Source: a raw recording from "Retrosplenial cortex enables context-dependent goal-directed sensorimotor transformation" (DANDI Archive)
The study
Thirsty head-fixed mice lick for water after a brief whisker deflection, rewarded only under one of two background noises; licking after a tone is always rewarded. The authors ask how context changes cortical activity from sensation to movement.

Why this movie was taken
One of many sessions imaging left dorsal cortex through the cleared skull while a blue laser targets one site per trial, to excite inhibitory neurons (VGAT-ChR2, inferred). Awake mouse PB187; jRGECO1a, brighter means more population calcium; single cells unresolved. One dF/F panel, grey scale -2.3% to +7.1%; anterior right, lateral up, midline along the bottom; top right corner outside the brain. Four 5 s trials are joined, so the picture jumps every 5 s; 0.1 s per frame. Pink noise (whisker rewarded). 1.0 s whisker, laser 1.0-2.0 s at x 72%, y 60%, lick ~2.1 s; 6.0 s whisker, lick ~6.4 s; 11.0 s no stimulus, no lick; 16.0 s tone, lick ~16.4 s. Water follows each lick listed. The last three trials have 1 s laser at a control site off the left edge. Blood volume, movement and laser light can alter brightness; no haemodynamic correction here.

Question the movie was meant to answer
Where and when does cortical brightness change around stimulus, laser and licking, and does it differ between trials?

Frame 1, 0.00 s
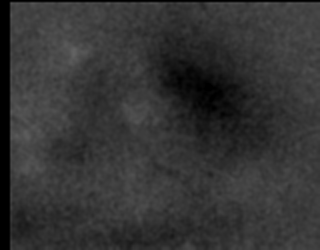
The dorsal cortex of an awake, thirsty mouse is waiting between events, one second before the whisker deflection. Its neurons carry jRGECO1a, which brightens when calcium enters firing cells, so each patch reports the pooled activity of many cell bodies and their neuropil. From other work, whisker touch first excites the primary and secondary whisker somatosensory areas and then frontal cortex, while the tongue and jaw areas can be briefly suppressed (PMC8285666). Context, here the rewarded pink noise, could alter how readily touch becomes a lick. The first trial will also excite inhibitory neurons at a frontal site close to tongue/jaw motor and anterolateral motor cortex, which should silence nearby pyramidal cells and test whether that node matters.

At this moment the cortex is quiet but not uniform. Most areas sit near baseline, while an oblique band lies about 2% below it, centred on the tongue/jaw somatosensory area. The band's medial flank reaches the future laser site, which is therefore already about 1% low before any light. A small area just posterior to the band is near baseline. With no stimulus or laser yet, this probably reflects ongoing fluctuation, such as a change in facial movement or arousal; blood volume could also contribute.

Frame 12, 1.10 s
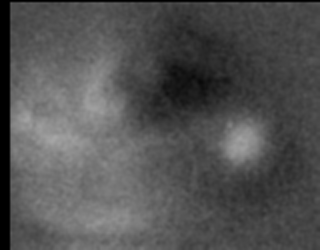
Barrel cortex responds at the moment the whisker moves, against a background that was already changing. Posteromedial cortex and a central patch between the whisker and tongue/jaw areas dipped by about 2% near 0.4 s and recovered. Between about 0.6 and 0.9 s a posterior patch and a small spot in orofacial cortex grew active, probably with spontaneous movement or arousal. At 1.0 s, the frame that contains the deflection, a new focus appears at the expected barrel site, rising from about 1% to 3%. That place and timing fit touch, although posterior activity was already climbing. By 1.1 s activity has also spread across posterior cortex to near the midline. The tongue/jaw area falls from about 1% at 0.8 s to below baseline. In other work whisker touch transiently suppresses this area (PMC8285666), but here the fall begins at 0.9 s, before the touch.

At the laser site a compact, round bright spot has appeared. It is a light artefact, since blue light raises jRGECO1a fluorescence without calcium (PMC4846379), so it says nothing about firing beneath. Cortex anterior and medial to the spot is slightly dim, consistent with inhibited pyramidal cells, although it was already low before the light took hold.

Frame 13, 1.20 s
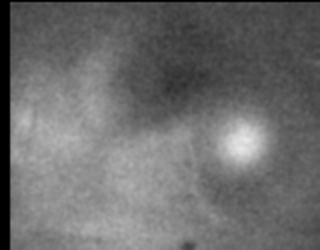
Within 0.2 s of whisker and laser onset, activity spreads forward through medial cortex and joins the posterior activity into one broad field. The strongest new rise lies about 2 mm behind the laser site and more medially, in medial sensorimotor cortex, probably limb and trunk areas. Touch-driven spread toward motor areas could contribute, but the breadth also fits body movement or arousal. Barrel cortex stays as active as at 1.1 s but stands out less. The tongue/jaw area climbs back from its dip. Thin vessel-like lines appear at the edge of the medial rise, so slight brain movement or blood volume may add to it.

The laser spot is brighter and has a wider, soft halo, as expected if blue light keeps building up photoswitched indicator; it hides whatever the cells beneath are doing. Cortex anteromedial to it has risen to about 1.3% while medial cortex has reached 3.3%. Local silencing may be limiting the rise there, but no deepening drop is visible.

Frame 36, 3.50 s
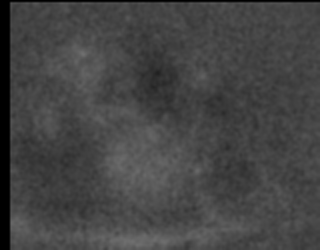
Cortical activity comes in two waves, and the mouse licks on the second, just after the laser ends. The first wave peaks near 1.3 to 1.4 s, when posterior, medial and orofacial cortex are all raised, then fades during the laser. Medial sensorimotor cortex begins a second rise at 1.9 s, still under the laser and 0.2 s before the lick at about 2.1 s, and peaks at 2.2 s with anterolateral cortex, at the tongue/jaw somatosensory area, and frontal cortex. Tongue and jaw commands, sensory feedback, water and body movement probably all contribute. Frontal activity fades first; the medial patch outlasts it and is still about 1% above baseline at 3.5 s.

The compact laser spot is gone by 2.4 s, as expected for a light artefact. Frontal cortex anteromedial to it doubles, from about 1.4% to 2.8%, within 0.1 s of laser offset. That fits release from inhibition, and rebound after such inhibition is known (PMC6892606), but the lick begins at the same moment. The late lick alone proves little, because this mouse took 1.2 s after one whisker cue in a session without laser.

The branching midline signal follows vessels. A calcium-insensitive control mouse brightens about as much there around licking, so brain movement or blood flow probably dominates it.

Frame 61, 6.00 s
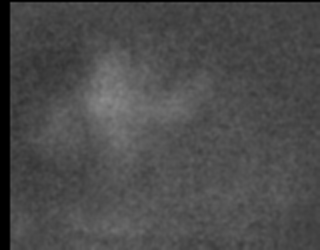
The cortex passes through several brief, spontaneous patterns, then barrel cortex responds to touch in the second trial. The medial sensorimotor patch from the last lick is faint by 3.9 s. By 4.3 s a compact posterior spot and an anterolateral patch near the tongue/jaw area are active. Posterior cortex then swings abruptly, from about 1.6% above baseline at 4.5 s to 2% below it at 4.7 s, and is nearly back by 4.8 s. No event or laser is listed, so this is probably a spontaneous withdrawal of activity; movement or blood volume could contribute, but the swing is quick and confined to posterior cortex and a posteromedial strip.

The new trial, joined at 5.0 s, begins with posterior and near-midline activity that fades by 5.6 s. At 6.0 s a strong patch appears at the expected barrel site and extends an arm forward toward orofacial cortex. It stood at only 0.7% at 5.9 s and 2.4% one frame later. Touch reaches barrel cortex within tens of milliseconds, and this frame averages the 0.1 s that follows the deflection, so a touch response is the likeliest reading. A similar step occurred at the whisker cue in trial 1. Frontal cortex shows no compact laser spot, as expected for the control site.

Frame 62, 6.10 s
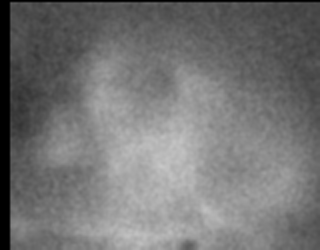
Within 0.1 s of the whisker deflection, activity spreads through central, medial and frontal cortex, about 0.3 s before the lick. The steepest rise is in medial sensorimotor cortex, near baseline at 6.0 s and now the most active area. Barrel cortex rises further but stands out less, while its forward arm has strengthened into an anterolateral patch at the tongue/jaw area. Known projections from barrel cortex to motor areas could carry touch forward this quickly, but body movement or arousal could also recruit so wide a field. The posterior lateral edge nearest the control laser stays slightly below baseline, so stray light is not producing this rise; light reaching inhibitory neurons there could even be holding that edge down.

Trial 1 showed a similar medial rise, one frame later, but cortex anteromedial to its laser site lagged further. Here that frontal cortex has already reached about three quarters of the medial level, against roughly 40 to 50% in trial 1. This supports local silencing in trial 1, although single trials also differ in starting state. Bright streaks and a dark spot near the midline suggest vessel movement or blood volume adds to the signal.

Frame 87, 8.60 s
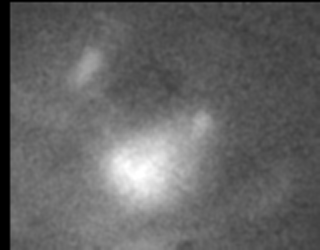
The cortex moves from a licking pattern to a prolonged medial one that probably reflects body movement. Medial sensorimotor cortex peaks at 6.3 to 6.4 s, as the mouse licks, and exceeds the top of the scale. Afterwards the broad activity condenses to that patch, the tongue/jaw area and a weaker frontal arc. Tongue and jaw commands, sensory feedback and water probably contribute. By 7.4 s the orofacial and frontal activity has largely faded, as in trial 1.

The medial patch does not simply decay: it pulses briefly at 7.3 s, drops to about half its peak by 7.6 s, then widens and strengthens to a second peak at 8.6 s, concentrated posteromedially with a small focus at its anterolateral tip. This regrowth means renewed calcium entry rather than slow indicator decay. Separate hindlimb and forelimb representations, active during stepping or postural adjustment, could explain the two foci. A compact posterolateral spot also strengthens. It lies between auditory and secondary whisker cortex and well behind barrel cortex, so sound or whisking could drive it.

Posterolateral cortex dips to its lowest at 7.0 s and recovers by 7.2 s, just as the control laser ends; suppression by that light or blood volume could cause this. Midline vessel signal rises around the lick and again at 8.2 s, fitting movement.

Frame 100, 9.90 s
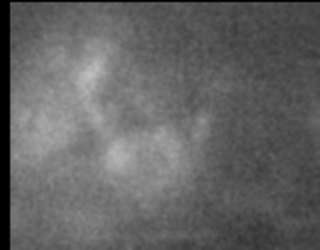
The medial movement-like episode ends, and posterior and sensorimotor cortex then re-engage with no listed event. The medial patch loses half its signal in about 0.3 s after 8.6 s and has faded to a quarter by 9.2 s. That is about as fast as jRGECO1a is known to lose signal after a stimulus (half-decay about 0.4 s, PMC4846379), so firing there probably fell sharply rather than tapering. By 9.2 s the cortex is nearly quiet, and a posterior area, possibly visual cortex, dips below its neighbours.

By 9.5 s activity has risen at or beside that dip and in anterolateral cortex. By 9.7 s several separate foci are active: the posterolateral spot between auditory and secondary whisker cortex, a compact spot at the posterior end of the medial patch, medial sensorimotor cortex and an anterolateral arc. The posterolateral and anterior medial foci lie near where they were at 8.6 s, which suggests the same areas are recruited again, perhaps by renewed whisking and postural movement. By 9.9 s the anterolateral arc has faded while posterior activity has broadened, perhaps with arousal. The posterior dip and rebound could be neural, but blood volume may contribute. Frontomedial cortex stays low.

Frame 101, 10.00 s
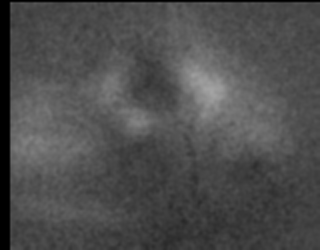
The cortex is now in a new trial, so the change since 9.9 s is a join between recordings and not a sudden shutdown of posterior and medial activity. One second before the no-stimulus time point, the third trial opens with the tongue/jaw somatosensory area most active, and a weaker extension reaches frontal cortex near the earlier laser site. With no stimulus, laser or lick listed, whisking, facial movement or arousal probably drives this, so orofacial activity alone does not signal a lick.

A compact central spot and a fainter focus lateral and posterior to it, near whisker somatosensory cortex, border a dim pocket. That pocket could reflect local suppression or the decline of earlier activity, but blood volume may contribute. Medial sensorimotor cortex is low, unlike the movement-like episode of trial 2. Cortex anteromedial to the earlier laser site is also low without any light there. Because medial cortex is quiet too, this is not the same as its lag behind a strong medial rise in trial 1.

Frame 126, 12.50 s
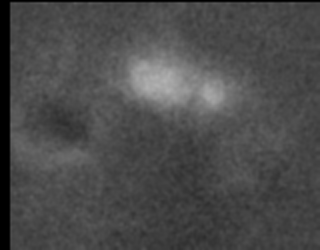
Lateral sensorimotor cortex breaks into a series of brief pulses although this trial has no stimulus or lick, while posterior cortex is held low for as long as the control laser is on. Medial cortex dips at 10.4 s and largely recovers by 10.8 s. From 11.4 s a patch between the whisker and tongue/jaw areas pulses about every 0.3 to 0.4 s: a first small rise, a strong crescent from 11.6 to 11.9 s, and further pulses at 12.2 and 12.5 s, often with a weaker frontal patch near the trial 1 laser site. The mouse may be moving its face or whiskers, but synchronized spontaneous volleys are as likely. Strong lateral activity with frontal recruitment is therefore not enough to indicate touch or licking. By 12.5 s the activity has two foci, the larger one and a small one in the tongue/jaw area.

Posterior cortex drops from 2.3% to about 2% below baseline between 10.9 and 11.1 s, as the laser starts. With brief interruptions it deepens to the bottom of the scale by 12.0 s, then recovers over half a second after the light ends. Stray light should brighten it, and another session of this mouse shows the same drop under this laser, so light reaching posterior inhibitory neurons probably silences it.

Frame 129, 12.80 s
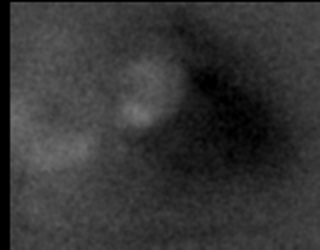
Sensorimotor cortex swings from activity into a broad low state between two pulses, while the lateral somatosensory patch and posterior cortex stay relatively active. The focus in the tongue/jaw area is lost by 12.6 s. The low region then deepens through 12.8 s into an oblique band from tongue/jaw somatosensory to frontal motor cortex. A similar band was low at 0.0 s, so these areas may enter this state together, perhaps as movement or arousal subsides. Below baseline need only mean less firing than usual.

The first drop, nearly 3% within 0.1 s, is faster than the roughly 0.4 s half-decay reported for jRGECO1a (PMC4846379). Yet a calcium-insensitive control mouse changes by little more than 1% per 0.1 s there, so blood volume or movement is unlikely to explain most of it. The control laser ended at 12.0 s and cannot directly explain it.

The patch between the whisker and tongue/jaw areas dims but keeps a rounded outline with a sharp anterior border, and a small focus strengthens at its posteromedial edge by 12.8 s. Meanwhile the posterior dip fills as its laser-off recovery continues, and the strip medial to it becomes more active, perhaps in visual cortex, showing that the cortex is not shutting down as a whole.

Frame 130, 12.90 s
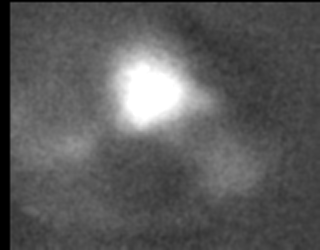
Neurons in lateral somatosensory cortex fire in a strong, synchronized burst, the largest of the pulses that began at 11.4 s, although this trial has no stimulus and the control laser ended 0.9 s earlier. The patch lies about 1 mm in front of the mapped barrel site, between it and the tongue/jaw area, so it probably covers anterior barrel and face cortex. Only modestly active at 12.8 s, it exceeds the top of the scale (+7.1%) within 0.1 s, so its true peak is hidden. So steep and focal a rise, without vessel-like lines, fits rapid calcium entry, and a calcium-insensitive control shows nothing like it.

A weaker frontal focus appears just medial to the trial 1 laser site, while cortex between the two stays dim. It sits between tongue/jaw, anterolateral and whisker motor cortex, so it could be the motor partner of either face or whisker cortex. Both foci appear in this one frame, so their order is unresolved. The same mouse shows near-identical bursts at this place in another session, with no listed stimulus at those times and no lick. A spontaneous volley or a facial or whisker movement could cause them; nothing here reports a touch.

The low band largely returns toward baseline, while posterior activity slightly strengthens. Strong activity here does not imply licking.

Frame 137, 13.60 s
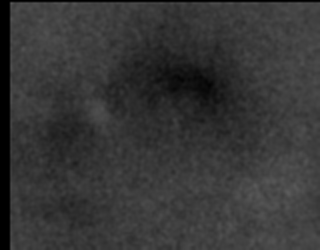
The lateral somatosensory burst collapses within half a second, and sensorimotor cortex falls back into a low state. The patch is still very active at 13.0 s, drops steeply by 13.1 s as central and frontal cortex also dim, then partly recovers at 13.2 s before disappearing by 13.4 s. The rebound follows the burst by about 0.3 s, the same spacing as the earlier pulses, so it is probably the last volley of that series. Posterior cortex stays active through the 13.1 s dip, so it is regional and not a change in overall illumination. So fast a drop outpaces the half-decay reported for jRGECO1a, but it is also several times faster than changes in a calcium-insensitive control, so blood volume or movement can account for only part of it.

Posterior activity broadens while the burst fades, perhaps through spread toward visual cortex or rising arousal, then gives way to a dip. The frontal focus fades too.

A dim crescent at the patch's anterolateral border extends back over its lateral part by 13.6 s. Recruited inhibition or cell fatigue could cause this, as could increased blood volume, but the border was already dim before the burst, so this is partly a return to the earlier state.

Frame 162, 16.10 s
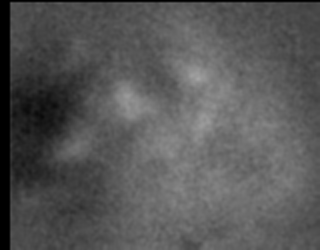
The cortex leaves its low state before the third trial ends, and the fourth trial is already active when the tone arrives. Lateral sensorimotor cortex stays low through 14.0 s, but by 14.4 s two foci within it have become active, probably with whisking or facial movement; they fade by 14.8 s while posterior cortex rises. At 14.9 s the patch that burst earlier, between the whisker and tongue/jaw areas, is active again.

After the join at 15.0 s, strong posterior activity gives way at 15.1 s to one brief pulse in that same lateral patch, which has mostly faded by 15.3 s as dim cortex surrounds it. By 15.7 s anterolateral and central foci, weaker frontal activity and a near-midline strip are active, so the mouse is probably moving or aroused before the tone. At 16.1 s, about 0.3 s before the lick, activity extends across frontal and medial cortex, as in trial 2. The tone may contribute through licking preparation, but its effect cannot be separated from this earlier activity.

Posterior cortex dips again at 16.1 s, just after the control laser starts, as it did in trial 3. Posterior dips at 4.7 and 15.3 s came without light, so spontaneous dips occur too, but the repeated timing suggests the laser suppresses this area.

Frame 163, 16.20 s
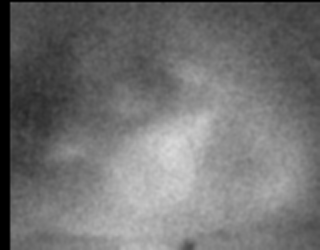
Medial sensorimotor cortex becomes strongly active within 0.1 s, after the tone and about 0.2 s before the lick. At 16.1 s it was only slightly raised; now it is the most active area, with a sharp lateral border and a weaker extension back along the midline. Similar medial rises came 0.1 to 0.2 s after the whisker cue in trials 1 and 2, so this response is not specific to touch. In another session of this mouse, two whisker cues that it did not lick to, under the unrewarded noise, gave almost no medial rise. So the response probably belongs to preparing or starting to lick, with the posture and arousal that go with it, rather than to the cue. Medial activity without a listed lick at 8.2 s still argues against a pure lick command.

The focus near barrel cortex fades and the anterolateral one weakens, so activity is redistributed rather than raised everywhere. Frontal cortex anteromedial to the trial 1 laser site forms a moderate patch, as in trial 2, which modestly supports local silencing in trial 1. The posterior dip partly fills while the control laser is on, as the broad rise sweeps in. A darker midline spot suggests that vessel movement or blood volume contributes there.

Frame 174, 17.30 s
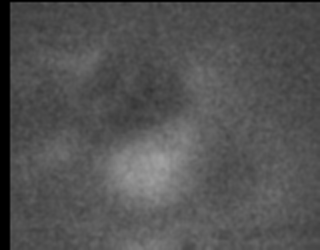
Orofacial and medial sensorimotor areas separate in time around the lick (about 16.4 s). At the lick, medial cortex, the anterolateral area and a frontal arc are active together. By 16.6 s the others fade and the anterolateral focus leads, staying prominent through 16.9 s. That timing fits tongue and jaw control with feedback from licking and water, and the focus lies just in front of the mapped tongue/jaw somatosensory area. The medial patch weakens through 16.9 s, then strengthens by 17.1 s as the anterolateral focus declines, and by 17.3 s is centred farther back. Trial 2 showed similar regrowth, so renewed limb or postural movement is likelier than slow indicator decay.

The frontal arc curves around a less active pocket just medial to the trial 1 laser site without light there, as it did in trial 2, so a pocket alone is not evidence of silencing.

Posterior and posterolateral cortex dip most at 16.7 s and largely recover by 17.1 s, just after the control laser ends. Like trial 3, the low period lies within the laser, broken only by the rise around the lick, so suppression by that light is the likeliest cause; blood volume could add to it. Midline streaks at the lick indicate vessel movement or blood flow.

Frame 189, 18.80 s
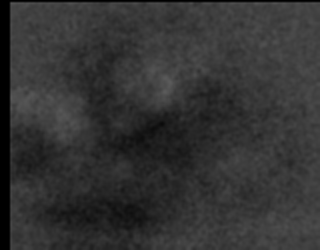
Sensorimotor cortex ends its movement-like episode and sinks into a broad low state about 2 s after the lick. The medial patch loses nearly half its strength by 17.6 s, then briefly re-forms around a compact focus at 17.8 s and is almost gone by 18.0 s. This suggests one last small volley, perhaps a limb or postural adjustment. Activity then lies in two lateral foci, one just in front of barrel cortex and one in the tongue/jaw area, probably with whisking or facial movement, as a dim pocket grows medial to them.

By 18.6 s most central cortex lies below baseline, and posterior cortex that was active at 18.3 s has become one of the lowest areas; with no laser on, this posterior dip is spontaneous. By 18.8 s a posterior patch and a lateral focus are active again, while the central band stays low and a near-midline strip has dropped. Similar low bands at 0.0 and 12.8 s support a recurring quiet state, but blood volume rising after movement could deepen this one. The control laser ended at 17.0 s, so it is an unlikely direct cause.

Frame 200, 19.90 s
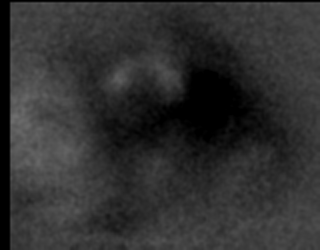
Sensorimotor cortex falls into the deepest low state of this movie about 3 s after the lick, while posterior cortex stays active. The lateral patch that burst at 12.9 s, between the whisker and tongue/jaw areas, first produces a brief rise at 19.0 s. By 19.2 s the tongue/jaw area just anterior to it drops below the scale floor (-2.3%), so its true depth is hidden. The low region then spreads back over the patch and covers it by 19.7 s, as a small central focus appears medially. By 19.9 s two lateral foci joined by a faint arc have returned there, perhaps with whisking, and the deepest part lies anteriorly again.

The sharp anterior border resembles that at 12.8 s, which suggests a recurring functional boundary, near the edge between whisker and tongue/jaw cortex. Withdrawn excitatory drive or recruited inhibition could account for the drop. So fast a fall and so quick a lateral recovery argue against slow blood-volume change alone, although movement or blood volume could contribute. Posterior activity, perhaps visual, peaks near 19.4 s and weakens. With no lick or laser listed, this is probably spontaneous.

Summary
The dorsal cortex of this thirsty mouse moves between localized sensorimotor activity and quieter states, and cues and licks fall on top of that ongoing activity. jRGECO1a reports pooled calcium from many neurons. From other work, whisker touch excites whisker somatosensory and then frontal cortex, and can briefly suppress the tongue/jaw areas (PMC8285666).

At both whisker cues a focus appeared at the expected barrel site in the stimulus frame itself (1.0, 6.0 s). Medial sensorimotor cortex rose 0.1 to 0.2 s after the whisker cues (1.2, 6.1 s) and the tone (16.2 s), before each lick. In trial 1 a compact light artefact marked the laser site, and the lick followed laser offset. Around licks, medial, tongue/jaw and frontal areas were active; medial activity outlasted or regrew after them (8.6, 17.1 s), probably with body movement. Without stimulus or lick, lateral somatosensory cortex pulsed every 0.3 to 0.4 s from 11.4 s, and the largest pulse saturated the scale at 12.9 s. Posterior cortex went low under the control laser in trials 3 and 4. Sensorimotor cortex ended in its deepest low state (19.2 to 19.9 s), with posterior cortex still active.

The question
The movie answers this partly. Brightness changes first at barrel cortex with touch, then in medial cortex after all three cues, then in tongue/jaw and frontal cortex around licks (2.2, 6.4, 16.4 to 16.9 s). Trials differ clearly, but their causes are hard to separate, because activity preceded the cues (0.9, 15.7 s) and strong activity occurred without stimulus or lick (11.6 to 12.9 s). In trial 1, cortex anteromedial to the laser reached about half the medial level, against two thirds or more in trials 2 and 4, and it doubled at laser offset, which fits frontal silencing; the lick began at the same moment. The late lick is weak evidence, since the same mouse took 1.2 s once without laser. The control laser is not neutral here: posterior cortex sinks with it. Every trial has pink noise, so context cannot be tested within this movie.

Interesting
First, medial sensorimotor cortex rises after both touch and tone before licks, yet barely changes after two unlicked whisker cues in another session of this mouse, under the unrewarded noise. It probably follows preparing or starting to lick, with the accompanying posture and arousal; its return without a listed lick at 8.6 s shows that other movement drives it too. I am fairly confident of the pattern; body video and many hit and miss trials in both contexts would test it.

Second, the control laser outside the brain seems to silence posterior cortex: the dip at 11.1 to 12.0 s spans the laser, and another session of this mouse repeats it in three of three trials. Scattered light reaching inhibitory neurons is the likeliest cause, though spontaneous posterior dips also occur (4.7, 15.3 s). I am moderately confident; the same light in mice without ChR2 but with a calcium indicator, or a shield over posterior cortex, would test it.

Third, a patch between whisker and tongue/jaw cortex bursts at 12.9 s, about 1 mm in front of the barrel site, together with a frontal focus, and the same mouse shows similar bursts in another session. The neighbouring tongue/jaw band falls low between bursts and in quiet periods (0.0, 12.8, 19.9 s). Changes this fast and large are absent from that region in a calcium-insensitive control mouse, so they are mostly neural; whether they are self-generated face or whisker movements or spontaneous volleys is open. Face video, faster imaging and somatotopic mapping would help.

